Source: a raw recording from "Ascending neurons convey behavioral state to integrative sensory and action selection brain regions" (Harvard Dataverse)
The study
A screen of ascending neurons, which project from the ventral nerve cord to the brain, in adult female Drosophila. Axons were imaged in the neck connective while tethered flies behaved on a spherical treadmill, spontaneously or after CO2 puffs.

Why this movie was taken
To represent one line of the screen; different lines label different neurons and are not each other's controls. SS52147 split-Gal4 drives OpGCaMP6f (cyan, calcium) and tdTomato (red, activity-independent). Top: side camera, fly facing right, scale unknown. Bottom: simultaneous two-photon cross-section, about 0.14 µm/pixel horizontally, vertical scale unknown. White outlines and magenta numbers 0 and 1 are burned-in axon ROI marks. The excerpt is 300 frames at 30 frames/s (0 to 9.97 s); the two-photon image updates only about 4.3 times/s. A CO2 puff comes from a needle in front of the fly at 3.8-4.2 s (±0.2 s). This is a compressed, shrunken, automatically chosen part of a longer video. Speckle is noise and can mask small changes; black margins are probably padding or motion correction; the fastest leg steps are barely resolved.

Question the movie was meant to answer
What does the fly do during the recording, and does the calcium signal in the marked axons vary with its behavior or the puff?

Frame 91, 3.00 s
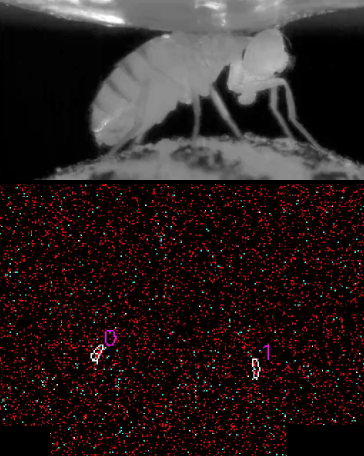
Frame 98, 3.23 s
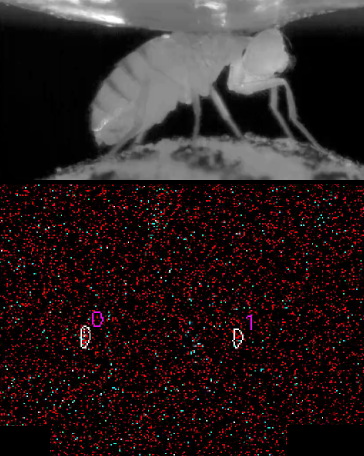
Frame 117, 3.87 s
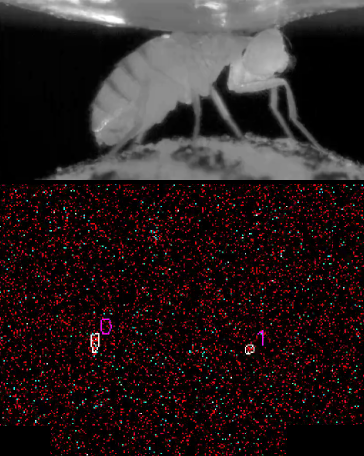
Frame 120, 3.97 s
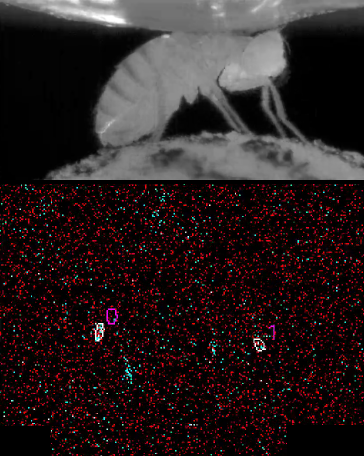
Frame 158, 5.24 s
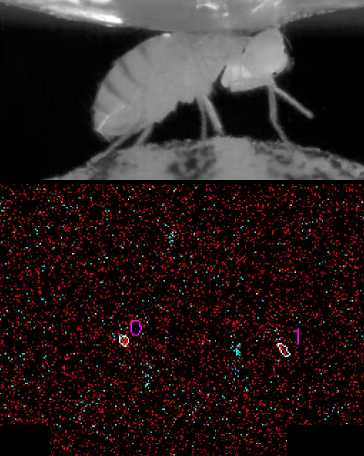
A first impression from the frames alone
Axon 0's one clear calcium rise spans the lurch and the braced near-stillness after it, then fades as the fly walks. Seen: OpGCaMP6f in axon 0 first exceeds rest in the update at about 3.97 s, stays raised at 4.27 and 4.53 s and on average through 4.87 s, and is near rest by about 5.3 s, with no tdTomato gain. For about 0.5 s of this (4.1-4.6 s) the fly barely turns the ball and stands unusually, with middle legs stretched forward and a hind leg drawn up under the abdomen. The signal falls after she leaves this stance and extends her hind legs behind her (by 4.8 s). Established: OpGCaMP6f outlasts firing and tdTomato is calcium-independent. Inference: besides reporting the puff or the sudden backward movement, the axon could report a braced, strongly loaded or abnormal leg posture, a sustained proprioceptive state the notes did not consider. Indicator decay after one short burst remains the simplest rival.

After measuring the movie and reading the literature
One puff-evoked axon signal, posture role undecided
In the single puff filmed, when a tethered fly lurches backwards, one marked neck axon and two unmarked spots near it brighten for about a second, and the recording cannot tell a short burst that fades slowly from a signal lasting through the odd stance that follows.

Only one puff was filmed, and neither the puff nor the posture was varied alone, so the cause of this signal cannot be tested here. A resting fly is puffed at about 3.8-4.2 s, jerks the ball backwards at 3.87-3.9 s, then stands with middle legs forward and a hind leg under the abdomen until about 4.6-4.75 s. The question was whether axon 0's calcium signal reports that stance.

The rise is there, in 1 of 1 event. Cyan excess goes from 12.2 +/- 4.9 to 41 in the first update, stays at 22-26 for four more, and is low by 5.3 s; no other five-update window reaches it (27.6 against 17.2). Red is unchanged in four of five updates and high in the fifth. Movement remains a minor worry: cyan correlates with ROI displacement outside the event (r=0.40). Rest brightness also drops over the movie (12.2 to 4.2), so walking looks like rest only against the early baseline.

The signal is not private to axon 0. Two unmarked patches without visible red brighten more clearly, and ROI 1 has one high update. What they are is unknown. The stance is also not still: the ball rocks by a few pixels per frame.

A short burst plus indicator decay explains all updates better than a drive lasting through the stance in 7 of 8 signal-by-timing comparisons. That preference is fragile. Under one assumed display timing it rests largely on the first bright update; without it, the stance model is slightly ahead in 3 of 4 signals. Under the other timing impulse stays ahead, but axon 0 itself is nearly tied and poorly explained by either (R2 0.21 and 0.18). So an onset response is needed, while continued firing afterwards is neither shown nor excluded. Puff and lurch models fit alike.

Could processing have made it? The panel is compressed, shrunken and thresholded, outlines cover axon edges, and the excerpt was chosen automatically from fluorescence traces, which favours windows containing a rise. These could distort amplitude and make the event look typical. They are unlikely to create cyan in three places at the lurch without red.

The nearest paper opened is the source, PMC10076225, which describes puff-responsive ascending neurons in another line and flags backward walking as a confound; its text does not name SS52147. PMC6197219 ties dMANs to pushing on the ball and PMC11446846 ties BRK ascending neurons to stance resistance. What remains is one unreplicated example in this line.

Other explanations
1. Puff sensation alone (about 30%, part of the 65%). For: puff box fits like the impulse (composite R2 0.79 vs 0.80) and slightly better in axon 0 with lag 0 (0.23 vs 0.21); SS36112 axons in the paper respond to gusts, not backward walking. Against: same timing as the lurch.
2. Backward lurch or push (about 35%, part of the 65%). For: lurch box fits equally; dMANs report pushing. Against: same timing as the puff; forward walking gives no similar rise and overall leg motion fits poorly (R2 <=0.05), though no second lurch from rest exists.
3. Onset response plus, or replaced by, a sustained posture/bracing signal (about 20%). For: without the first update, stance fits axon 0 slightly better under synchronous display; the level is flat at about 23-26 for three updates. Against: onset peak; worse in 7 of 8 full fits; ball not still.
4. Motion or focus artefact (about 10%). For: ROI displaced 11.9 and 11.5 px in two event updates; r=0.40 with c0; last raised update has high red; outlines hide edges. Against: no red gain in 4 of 5 updates; walking displaces the ROI by 15 px on average without such a rise.
5. Contamination from neighbouring cyan processes (about 5%). For: patch 1 co-varies with axon 0 (r=0.79; patch 2 only 0.23). Against: patches are spatially separate and panel cyan rises little (8.7 to 9.2-9.9).

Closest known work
PMC10076225 (source, opened in part): nearest. Same: puff-evoked ascending-neuron transients in the same preparation, kernel modelling, backward walking as confound. Differs: worked out for SS36112; SS52147 not named; no bracing claim.
PMC6197219 (opened, passages). Same: dMAN axon events accompany all-leg pushing on the ball, and indicator decay prevents ordering. Differs: other neurons, GCaMP6s, hundreds of events.
PMC11446846 (opened, passages). Same: BRK ascending neurons linked to active stance resistance. Differs: halting and grooming, no puff; nothing shows that SS52147 labels BRK.
PMC7752136, PMC8665017 (not opened, abstracts only): central neurons encode leg joint position.
LEFT AS NEW: only that one SS52147 axon and two unmarked cyan-only patches rise at one puff; no mechanism.

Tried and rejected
First contour search mistook speckle for outlines; replaced by digit-anchored contours, checked by montage. Core brightness including outlines was discarded. R-minus-B falls in the event because white pixels cancel, so raw red was used. Ball estimate first clipped at 12 px, redone at 20 px. CORRECTIONS to my first version: it said impulse beat stance in both lags; a check shows one reversal (patch 2, synchronous) and reversals in 3 of 4 signals when the first update is dropped, and the patch 2 comparison in a check let the two models use different lags. It also called walking 'near rest', which holds against early but not late rest. The verdict is therefore changed from 'not supported' to 'cannot tell'. A check failed (missing module).

